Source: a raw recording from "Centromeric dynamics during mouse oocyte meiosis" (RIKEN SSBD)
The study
The collection holds confocal time-lapses of mouse oocytes in meiosis, on SUMO, PIAS ligases, Sgo2 and PP2A at centromeres, and on centromeric cohesion.

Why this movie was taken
It is one of several recordings of oocytes expressing dominant-negative PIAS tethered to kinetochores through a Rec8 fragment and CENP-C. Here the fragment is, by its name, non-cleavable (nc); companion movies use a cleavable one. Left: fluorescence, a maximum projection of 10 planes 2.6 µm apart; green is mNeonGreen on the fusion, magenta is H2B-mCherry (chromosomes). Right: transmitted light, middle plane only. Each panel is 30 µm wide, 0.119 µm per pixel. 161 frames, about 5.86 min apart, 0 to 937.1 min; time zero is the start of the recording, and the stage there is not recorded. Images are smoothed, gamma 0.8, with one fixed contrast per channel, so a weak channel may show mostly background. Bleaching is uncorrected, 8 frames are missing (black), and jumps of the whole field are probably the microscope re-centring. The projection hides depth. Nobody chose this recording for what it shows.
Question the movie was meant to answer (inferred from the record): where is the non-cleavable fusion seen over time, and how do the chromosomes behave in an oocyte expressing it?

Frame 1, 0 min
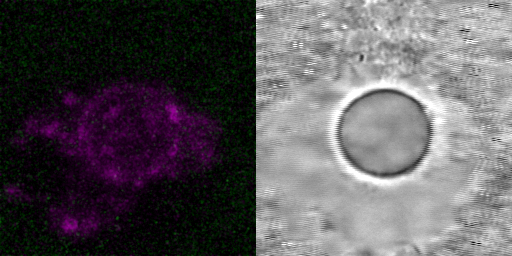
This is a fully grown mouse oocyte still arrested in prophase I, with its nucleus (the germinal vesicle) intact. The smooth, dense sphere about 11 µm across is the nucleolus, lying in clearer nucleoplasm with granular cytoplasm beyond. H2B-mCherry marks chromatin as a faint shell around that sphere, plus brighter clumps on the shell and elsewhere in the nucleus. This resembles the surrounded-nucleolus arrangement, which in other work goes with transcriptional silence and competence to mature. No condensed bivalents are visible yet.

Normally, rising Cdk1 activity breaks down the nuclear envelope, and chromosomes condense and biorient on a spindle over several hours. Once the APC/C activates separase, cleavage of Rec8 along the arms lets homologs part in anaphase I and a polar body forms. Sgo2 and PP2A protect centromeric Rec8, holding sister chromatids together until meiosis II.

The experiment tethers dominant-negative PIAS to kinetochores through CENP-C, probably to perturb SUMO ligation there. The Rec8 fragment, by its name, should resist separase, so the fusion should stay joined through anaphase, if the oocyte reaches it. At present mNeonGreen forms no centromeric foci, and its weak diffuse signal is lower in the nucleus than in the cytoplasm. The fusion is therefore probably made but kept largely out of the nucleus, although cytoplasmic autofluorescence could contribute to that contrast.

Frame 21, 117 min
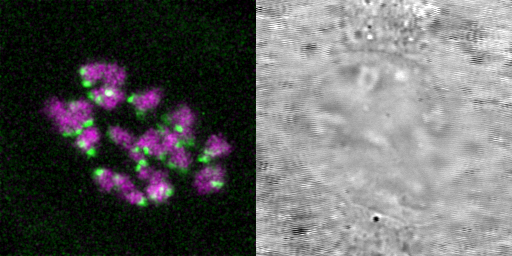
The oocyte has resumed meiosis and entered prometaphase I. The nucleus and its 11 µm nucleolus stay whole through 53 min, while chromatin thickens into strands. At 59 min the nucleolus turns mottled; by 64 min only a small remnant is left and the nuclear boundary is ragged, as expected when Cdk1 disassembles lamina, pores and nucleolus together. By 94 min H2B-mCherry resolves into compact, separate bodies, probably bivalents, scattered without a plate in a region still poor in granules.

The fusion follows breakdown in two steps. At 64 min its diffuse signal, until then much lower in the nucleus, nearly evens out between the former nuclear region and the cytoplasm. Kinetochore foci then appear by 70 min and brighten until about 90–100 min. By 117 min they are sharp and many cap chromosome ends, fitting mouse telocentric centromeres. One elongated body with foci at both ends has two lobes, so it is either a stretched bivalent or two that overlap. The order of events favours breakdown giving cytoplasmic fusion access to centromeres. Tighter binding could add to it: in chicken cells CENP-C is mobile in interphase but immobile in mitosis (PMC8942963).

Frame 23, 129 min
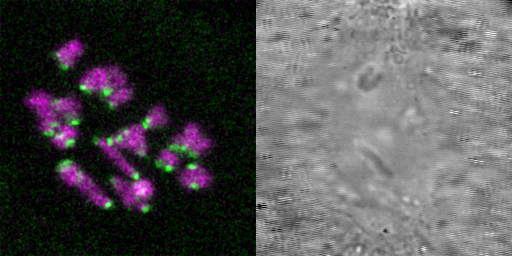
The bivalents are being pushed and pulled, probably by microtubules of a forming spindle. The group opens out without a plate: one bivalent at its edge moves away from its neighbours by 123 min, and chromatin-free space widens in the middle. Many upper and left-hand bivalents keep foci on their inner edge and arms outward, as expected around a central ball of microtubules, which in other mouse oocytes precedes bipolarity.

By 129 min a central bivalent is drawn into a thin, straight rod about 6 µm long with fusion at opposite ends; it also shows in transmitted light. Its homologous kinetochores are probably pulled apart while chiasmata, held by arm cohesin, resist. A longer body of nearly 8 µm also has foci at its ends, but it looked like two lobes at 117 and 123 min, so it could be two overlapping bivalents. Most bivalents remain compact, so tension is not shared.

The fusion stays on centromeres throughout. Whether PIAS disruption promotes this stretching cannot be judged without a control.

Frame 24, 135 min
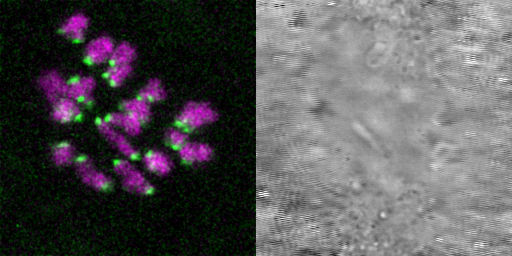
The bivalents are still being sorted in prometaphase I, and contacts between neighbours are loosening. The longer rod now looks like two bodies, one compact with a fusion cap and one about 5 µm long with foci at both ends. Because the second already has two opposed centromere ends, two overlapping bivalents explain the longer rod better than homologs splitting early.

The thinner rod is more convincing: it keeps its length, near 6 µm, its foci at both ends and its transmitted-light profile. Below it, a merged cluster resolves into a rounder bivalent and a roughly 5 µm one with fusion at both ends. These elongated bivalents lie nearly parallel, perhaps along a first shared pulling axis, with intact chiasmata resisting.

Elsewhere, several upper bivalents still turn their foci toward the centre, so biorientation is incomplete and no plate has formed. The fusion remains centromeric.

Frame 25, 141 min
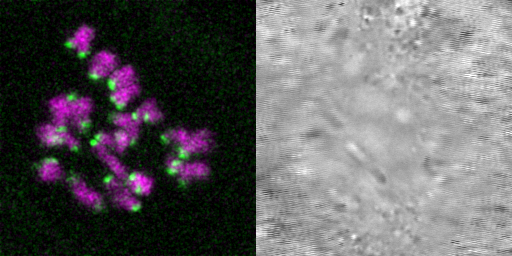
The bivalents are still being shuffled by prometaphase forces, with no plate and no lasting separation of the group. The whole set drifts together, but relative to it the round bivalent near the lower end of the thin rod moves up against that end, and two upper bivalents become one outline in projection. Contacts are therefore forming as well as breaking, so the loosening noted at 135 min was not a steady trend.

The thin rod stays about 6 µm long, and transmitted light now shows more of its length. Lasting over at least three time points, its stretch fits sustained opposing pull on homologous kinetochores, with chiasmata still holding. Two neighbours remain elongated nearly parallel to it, whereas the upper bivalents keep their foci inward, probably without stable biorientation.

The fusion remains at centromeres; dimmer foci on the lower-left elongated bivalent could simply reflect a change in depth.

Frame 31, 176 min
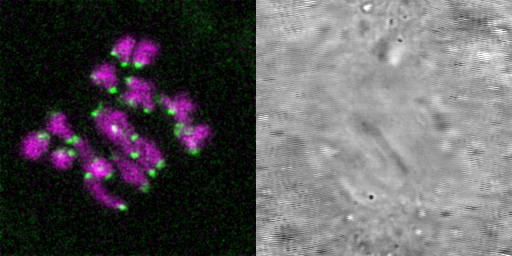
The bivalents are beginning to share a pulling axis, as they would if the microtubule array were becoming bipolar. From about 152 min, the central ones gather into elongated, nearly parallel bodies, and by 176 min several carry fusion foci toward opposite ends. The lower-left bivalent keeps this orientation throughout most of the interval, though it bends by 176 min. This persistence suggests that more homologous kinetochores are under opposing pull while chiasmata hold.

Attachment remains uneven. The uppermost bivalents come together but still turn their foci mainly inward, and the left-hand group stays rounded, with most foci facing the centre. The set still spans about 20 µm without a plate, so this is prometaphase, with congression incomplete.

The thin rod is clear until 152 min, then overlaps its neighbours. Transmitted light still shows a rod of about 7 µm, but that may be another bivalent, so its continued stretch is uncertain.

The fusion stays centromeric, and no homolog separation is evident; its resistance to separase is still untested.

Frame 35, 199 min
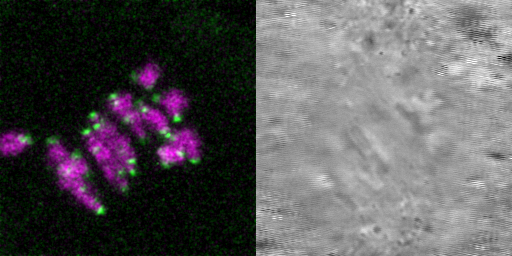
The bivalents are organising along a common axis, as expected when the microtubule array becomes bipolar and homologous kinetochores are pulled toward opposite poles. The central bivalents sit increasingly side by side, and by 199 min most of their fusion foci lie near the two ends of the group. Paired parallel rods in transmitted light support this alignment. The array now resembles a loose, incomplete band across the presumed spindle axis, so this is probably late prometaphase with the plate only starting to form.

Part of the rounded left-hand group draws into a file parallel to the central bivalents by 182–187 min. Its projected outline, about 14 µm long with the outermost bivalent and still about 10 µm without it at 199 min, is probably several overlapping bivalents rather than one stretched bivalent. The outermost one separates by 193 min and drifts away, with its fusion facing inward. It may be mono-oriented or weakly attached. The uppermost pair approaches the others, then parts between 193 and 199 min, so congression remains uneven.

The fusion stays centromeric, with no coordinated homolog separation.

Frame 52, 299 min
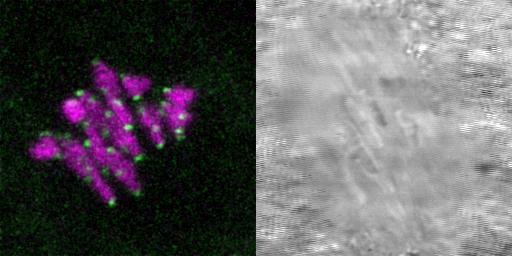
The spindle recaptures its stray bivalents but does not hold the set in a tight plate, so the oocyte is still in late prometaphase I. By 211 min a bivalent has left the right flank, and at 217–228 min its fusion foci face the group. By 234 min its foci lie at opposite ends along the shared axis, and by 240–246 min it has probably rejoined. This order fits homologous kinetochores attaching to opposite poles before congression. The left outlier also returns by 246 min, so its earlier drift was reversible, although it remains rounded at the margin.

By 246–264 min, many foci line the two faces of a broad band. By 299 min the bivalents stagger along the axis in narrow files, with foci scattered inside. The longest file, about 13 µm, carries internal foci and probably holds bivalents end to end, so this is not clear evidence of homolog separation. Faint parallel streaks in transmitted light, probably spindle fibres, support a bipolar array. Unbalanced pulling or unstable attachments could explain the loosened alignment; PIAS disruption might contribute, but a control is needed. The foci have been dimming slowly while H2B-mCherry holds steady, as bleaching of a slowly exchanging kinetochore pool would produce.

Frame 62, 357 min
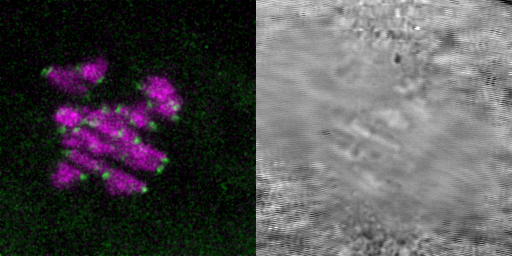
The oocyte remains in prometaphase I: its spindle turns while still failing to hold every bivalent in a plate. The shared axis of the bivalents swings by roughly 25–30°, mostly after 328 min, and the rods in transmitted light turn with it. Chromosomes and microtubule array are therefore probably rotating as one unit, although drift of the whole oocyte could contribute.

Alignment again comes and goes. A rounded bivalent detaches from the left flank at 310–316 min and is back against the group by 328 min. The uppermost pair then breaks contact by 346 min and stays several micrometres away, displaced partly toward one presumed pole. Such repeated loss and recapture fits unstable kinetochore–microtubule attachments or unbalanced pulling; a PIAS effect remains unproven.

The long files of 299 min break up by 310 min, supporting overlap of several bivalents rather than homolog separation. The fusion stays in centromeric foci, many at opposite ends of aligned bodies, with no sign of anaphase.

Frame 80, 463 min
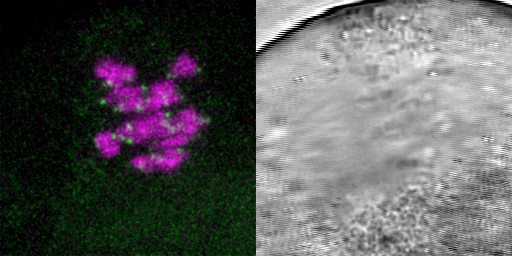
The oocyte is still in prometaphase I about 6.7 h after nuclear breakdown: its spindle keeps turning and recapturing bivalents without holding them all in a plate. The shared bivalent axis swings roughly 35°, mostly before 428 min, and the transmitted-light rods and streaks turn with it. The oocyte edge also comes into view, leaving the nearest bivalents about 6 µm from it in this plane. The chromosomes may be approaching the cortex, but whole-cell rolling could produce both changes.

At 375 min bivalents lie off the central group toward both presumed poles. The lower-left rounded one stands clear by 410–428 min, its visible fusion facing the group, and is back beside it at 463 min. The upper-left pair regains contact by 445 min, while one upper-right bivalent remains out. Congression normally takes about 4 h in mouse meiosis I (PMC6680117), so these strays are late. They could keep the spindle checkpoint active, which this movie does not measure.

The fusion remains centromeric, but its foci have lost roughly half their displayed brightness since about 140 min. The decline is gradual and H2B-mCherry does not share it, so loss of depth explains it poorly. Bleaching of bound fusion is likely, and slow release is possible: diffuse cytoplasmic signal grows meanwhile. Homologs show no coordinated separation.

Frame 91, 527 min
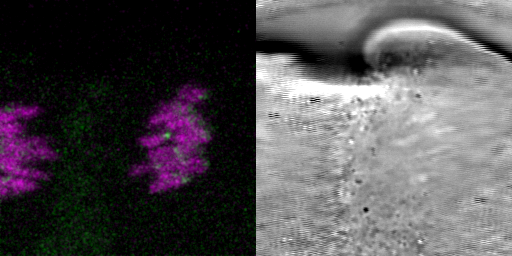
The oocyte has entered anaphase I: homologous chromosomes start to separate between 515 and 521 min, about 7.6 h after nuclear breakdown. Beforehand, the lower-left bivalent joins the band by 486 min, and the upper-right one, its foci at opposite ends at 492 min, has rejoined by 515 min. This near-complete biorientation probably let the checkpoint release APC/C and separase. At 521 min most homologs have parted, but the uppermost chromosomes still bridge the two sets.

By 527 min nothing visible crosses the gap, and the sets lie about 9 µm apart at their inner edges, arms trailing inward. Arm cohesion has therefore been lost sufficiently for wholesale segregation despite the non-cleavable fusion; sister cohesion remains untested. Overlying cortex dents and bulges, probably as cytokinesis begins, though no polar body has formed yet.

The fusion foci, already dimmed over hours, lose about another quarter of their displayed brightness by 527 min but persist toward the visible set's poleward face. H2B-mCherry dims by a similar fraction, so the chromosomes spreading, moving or changing depth could account for much of this. Weaker CENP-C binding as Cdk1 activity falls is possible but not required.

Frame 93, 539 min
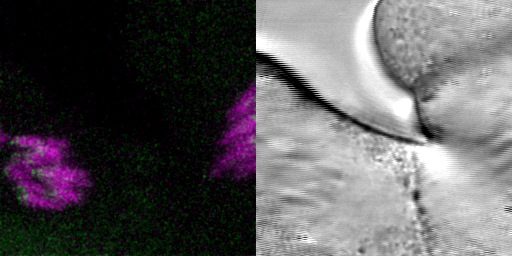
The oocyte is in late anaphase I, and cytokinesis is under way as the homolog sets keep moving apart. The gap between their inner edges widens from about 9 µm to 12 µm at 533 min and 14 µm at 539 min, with no visible chromatin left between them. Spindle elongation probably contributes, although the sets also draw in their trailing arms. The visible left-hand set becomes more compact.

The broad cortical dip sharpens into a furrow beside a swelling lobe, supporting the earlier reading of cytokinesis. A loose row of granules beneath it becomes a thin line midway between the sets, probably the spindle midzone where antiparallel microtubules overlap. In other cells this region concentrates the RhoA signal for contractile-ring assembly. Polar-body separation is not yet complete in this view.

The fusion stays weak but centromeric in both sets, strongest toward the poleward faces at 533 min, so kinetochores lead the chromosomes. H2B-mCherry also remains dimmer than in the metaphase band, so the weak foci alone do not show reduced centromere binding.

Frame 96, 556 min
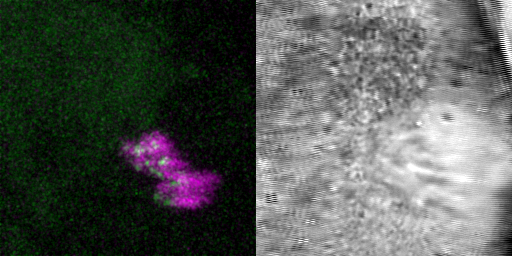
The oocyte is finishing cytokinesis around one retained chromosome set and shows no sign of rebuilding a nucleus. At 545 min the lobe lies flattened against the oocyte along a longer dark boundary, as expected if the furrow has cut inward to form a polar body, though completed abscission is not shown. The field then shifts, leaving the other set out of view.

The visible set is probably the oocyte's, since it lies beneath that boundary and keeps its shape. By 556 min its rods occupy granule-poor cytoplasm near the cortex. It remains condensed in one group, consistent with passage toward meiosis II without interphase.

The fusion foci become more distinct, lining the face toward the oocyte interior, with most arms pointing cortexward. Centromeres therefore still lead, and the fusion was not lost from them at anaphase. H2B-mCherry brightens too, so closer packing of the chromosomes or a change in depth could sharpen the foci without any renewed CENP-C binding. Sister cohesion cannot be resolved.

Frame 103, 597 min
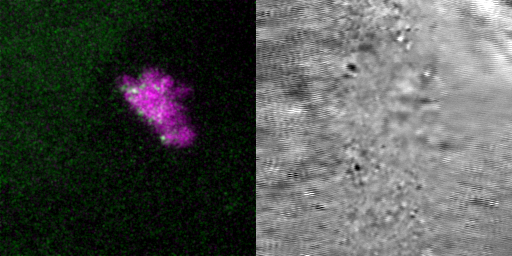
The retained chromosomes close ranks after anaphase I, as in the interkinesis between the two divisions, and have not yet begun a recognisable metaphase II arrangement. At 556–568 min they form two lobes joined by a narrower waist. The waist fills in by 586 min, and the set becomes a continuous wedge, shortening from about 13 to 11 µm in projection before easing to 12 µm by 597 min. Its long axis tilts about 20° one way by 568 min, then some 35° back by 597 min, so spindle remnants or a new array may be repositioning it, though rolling of the oocyte could also contribute.

About 80 min after anaphase onset, H2B-mCherry remains dense and no nuclear outline or nucleolus appears, further supporting passage without interphase. In normal mouse oocytes interkinesis occupies roughly 40–80 min after anaphase onset (PMC6680117), so this pause is not unusual.

The fusion foci stay mostly along the interior-facing edge, with arms trailing cortexward. This anaphase polarity persists, and no opposing row of foci shows sister kinetochores bioriented. Fusion and H2B-mCherry both brighten to about 580–586 min and then ease, so packing of the chromosomes, or depth, explains the change better than renewed CENP-C binding.

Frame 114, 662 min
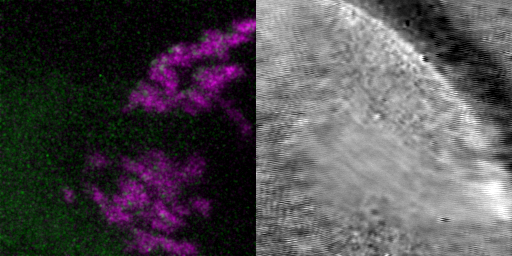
The retained chromosomes abandon the tight anaphase cluster and are probably being sorted in prometaphase II. By 615 min the wedge opens into separate arms; the spread reaches about 20 µm at 627–644 min, then begins to draw in, to about 16 µm by 656 min. At 662 min small condensed bodies still lie off the group and there is no plate. Around them the cytoplasm becomes smooth and faintly streaked while granules stay at its rim, suggesting that a spindle is assembling and pulling the chromosomes about. No nucleus re-forms. In normal mouse oocytes prometaphase II starts about 80 min after anaphase onset, when chromosomes individualise and may lie up to 15 µm from the centre (PMC6680117). This dispersal, starting near 95 min, is therefore not by itself abnormal; individual chromatids cannot be counted here.

A second set comes back into view by 644 min. It is probably the polar-body set, because it sits near the oocyte edge, outside most of the diffuse cytoplasmic fusion signal, but the projection cannot place it in depth. It carries clearer fusion foci, whereas those on the retained set are faint. The retained set's H2B-mCherry dims as the chromosomes spread, so less overlap in projection may explain part of that difference, as may depth.

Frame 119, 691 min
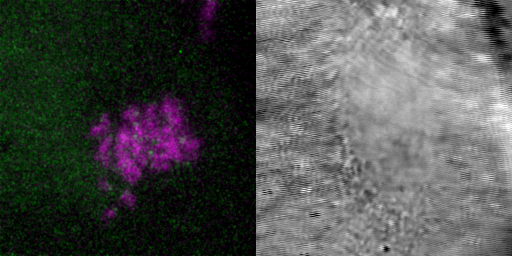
The retained chromosomes keep gathering in prometaphase II, so their wide scatter was largely reversible. By 668–685 min most lie in a mass 13–14 µm long. An outlier on one flank stays clear through 674 min and probably rejoins by 679 min, while one or more small bodies lie beyond the opposite flank at 668 min and again at 679–691 min. Microtubules are probably capturing chromosomes unevenly. Smooth, streaked cytoplasm beside and partly over the mass suggests a spindle, or a remnant of the first one.

No bipolar plate is evident: fusion foci lie inside the mass rather than along two faces, although a plate viewed end-on could look similarly rounded. The small outliers could be dyads or prematurely separated chromatids.

Foci are again visible on the retained set, especially at 668 min, so their faintness at 662 min was not complete loss. The second set keeps clear foci, but by 679–685 min lies largely within the oocyte's outline in projection, making its polar-body identity less certain.

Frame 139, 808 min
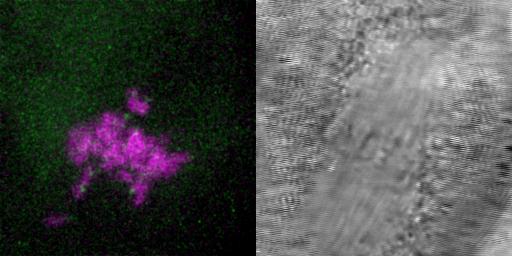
The oocyte has assembled what is probably a bipolar meiosis II spindle, but it does not hold all its chromosomes at the equator. At 703–709 min the retained set loosens again. By 750–767 min most chromosomes lie in a broad band, with smooth cytoplasm lengthening around them. By 808 min a streaked, granule-poor zone about 10 µm wide extends from both faces of the band, so a newly organised spindle now explains it better than a remnant of the first. Between 791 and 808 min this zone and the band tilt together, probably as the spindle rotates.

Small condensed bodies lie off both faces at 750 min. From about 756 to 808 min at least one stays 11–15 µm from the band's centre toward one presumed pole, and around 773–779 min several trail back from it to the band. Others off the opposite face come and go. Chromosomes in normal metaphase II stay within about 2 µm of the equator (PMC6680117), so these are clearly unaligned. Unstable attachment of dyads, or single chromatids unable to biorient, could leave them there; a PIAS effect needs a control.

The sparse fusion foci form no clear opposing rows, so sister biorientation is unproven. No anaphase II is evident. The second set has left view.

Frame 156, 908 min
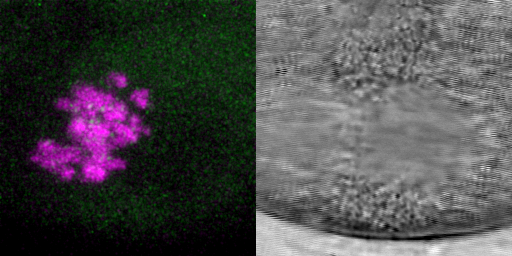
The oocyte remains in meiosis II, with a bipolar spindle that gathers its chromosomes and then partly loses the alignment. At 826 min two small bodies lie off one face; between 838 and 873 min almost all chromosomes form one broad band, many arms stretched along the spindle axis. At 879 min one body appears about 11 µm from the band's centre on the left, and at 884 min one lies about 8 µm out, probably the same one returning. By 908 min two bodies stand off one face and a larger cluster off the other. Repeated capture and loss again fits unstable attachment or single chromatids, though depth can alter which bodies look separate.

The granule-poor spindle, crossed at its equator by a row of chromosomes, swings about 65° before 873 min and then holds steady. The nearest oocyte edge and the diffuse fusion signal turn with it, so whole-oocyte rolling probably explains much of this, and perhaps the earlier tilt attributed to spindle rotation. The spindle stays roughly parallel to the cortex, as in normal metaphase II.

No anaphase II is evident. Fusion foci remain sparse and mostly inside the mass, leaving sister biorientation unproven.

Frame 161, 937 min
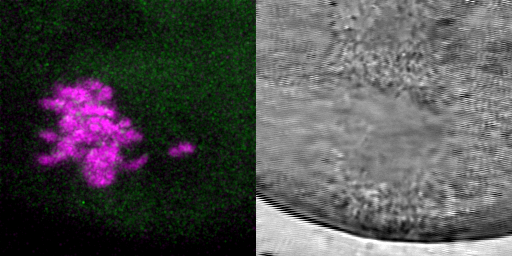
The meiosis II spindle keeps exchanging chromosomes between its equator and its poles, and the recording ends without anaphase II. One body stands about 2 µm off the left face at 914 min, then rejoins with most of that side's cluster by 925–931 min. A small body off the opposite face is last clear at 920 min. From that face a thin arm reaches out at 925 min and is gone by 931 min. By 937 min a two-lobed body about 3 µm long lies roughly 10 µm from the band's centre, toward the presumed right pole.

That body was not distinct six minutes earlier, so it probably moved poleward at about 1 µm/min, as a dyad or chromatid attached to one pole might. The spindle is otherwise steady, so whole-oocyte rolling cannot explain this. Remaining in meiosis II about 7 h after anaphase I fits normal Emi2-dependent arrest, although alignment is unstable. Fusion foci stay sparse inside the mass; whether the fusion causes this instability needs a control.

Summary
A mouse oocyte uses Cdk1 to leave prophase arrest, microtubules to biorient its homologs, and separase to release them, while protected centromeric cohesin keeps sister chromatids together for meiosis II. This oocyte holds an intact nucleus until about 53 min and loses it between 59 and 64 min; separate condensed bivalents follow by 94 min. Prometaphase I is long: bivalents begin to share an axis by 176 min, but single ones keep leaving and rejoining, and some are still unaligned at 463 min. The last strays join the band by 515 min, and homologs begin to separate by 521 min, about 7.6 h after nuclear breakdown. A furrow forms by 539 min, but completed polar-body abscission is never shown. The retained chromosomes pack together until about 600 min with no nucleus re-forming, disperse over about 20 µm at 627–644 min as prometaphase II begins, and probably occupy a bipolar spindle by 808 min. That spindle gathers and loses chromosomes until 937 min without anaphase II, consistent with normal arrest but with unstable alignment.

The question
The movie answers this partly. The fusion is weak and mostly outside the nucleus at first, enters at 64 min, forms centromeric foci by 70 min, and caps chromosome ends sharply by 117 min. The foci dim gradually, by roughly half between about 140 and 463 min, drop by about another quarter at anaphase I, brighten as the retained set compacts (to about 580 min), and are weak and sparse from 615 min on. The chromosomes align slowly and unevenly, yet homologs separate, so the fusion did not block anaphase I. Two non-cleavable and two cleavable companion recordings also keep centromeric foci after anaphase I, and in all three whose meiosis II chromosomes were followed, small bodies leave the band. The differences expected from cleavage are therefore not obvious. Whether the fragment escaped cleavage, whether sisters stayed joined, and whether PIAS disruption caused the misalignment need oocytes without the fusion and more measurements.

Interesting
1. The fusion reaches centromeres only after the nucleus opens: diffuse signal evens out at 64 min, and foci follow by 70 min. Nuclear exclusion is the likely reason, while tighter CENP-C binding in M phase could add to it. The timing is certain, the cause moderately so. A nuclear-targeted fusion, Cdk1 inhibition and FRAP would test it.

2. The foci dim over hours while H2B-mCherry holds steady and diffuse cytoplasmic signal rises from about 350 min. A bleaching, slowly exchanging kinetochore pool alongside continued translation would do this, as would slow release; autofluorescence, or the field moving toward the oocyte edge, could mislead. The further drop at anaphase I is shared by H2B-mCherry and also occurs in a cleavable companion, so it need not mean cleavage or lost binding. Confidence is moderate. Varying the imaging interval and FRAP would separate these.

3. Small bodies repeatedly leave the meiosis II band: one or more stay 11–15 µm out from about 756 to 808 min, one is out at 879 min, and a two-lobed one about 11 µm out at 937 min. Normal metaphase II chromosomes stay within about 2 µm of the equator (PMC6680117). They could be dyads with unstable attachment or chromatids separated early. Their displacement is fairly certain, their identity unknown. Chromosome spreads with centromere counting, and cold-stable microtubule staining, would distinguish these.

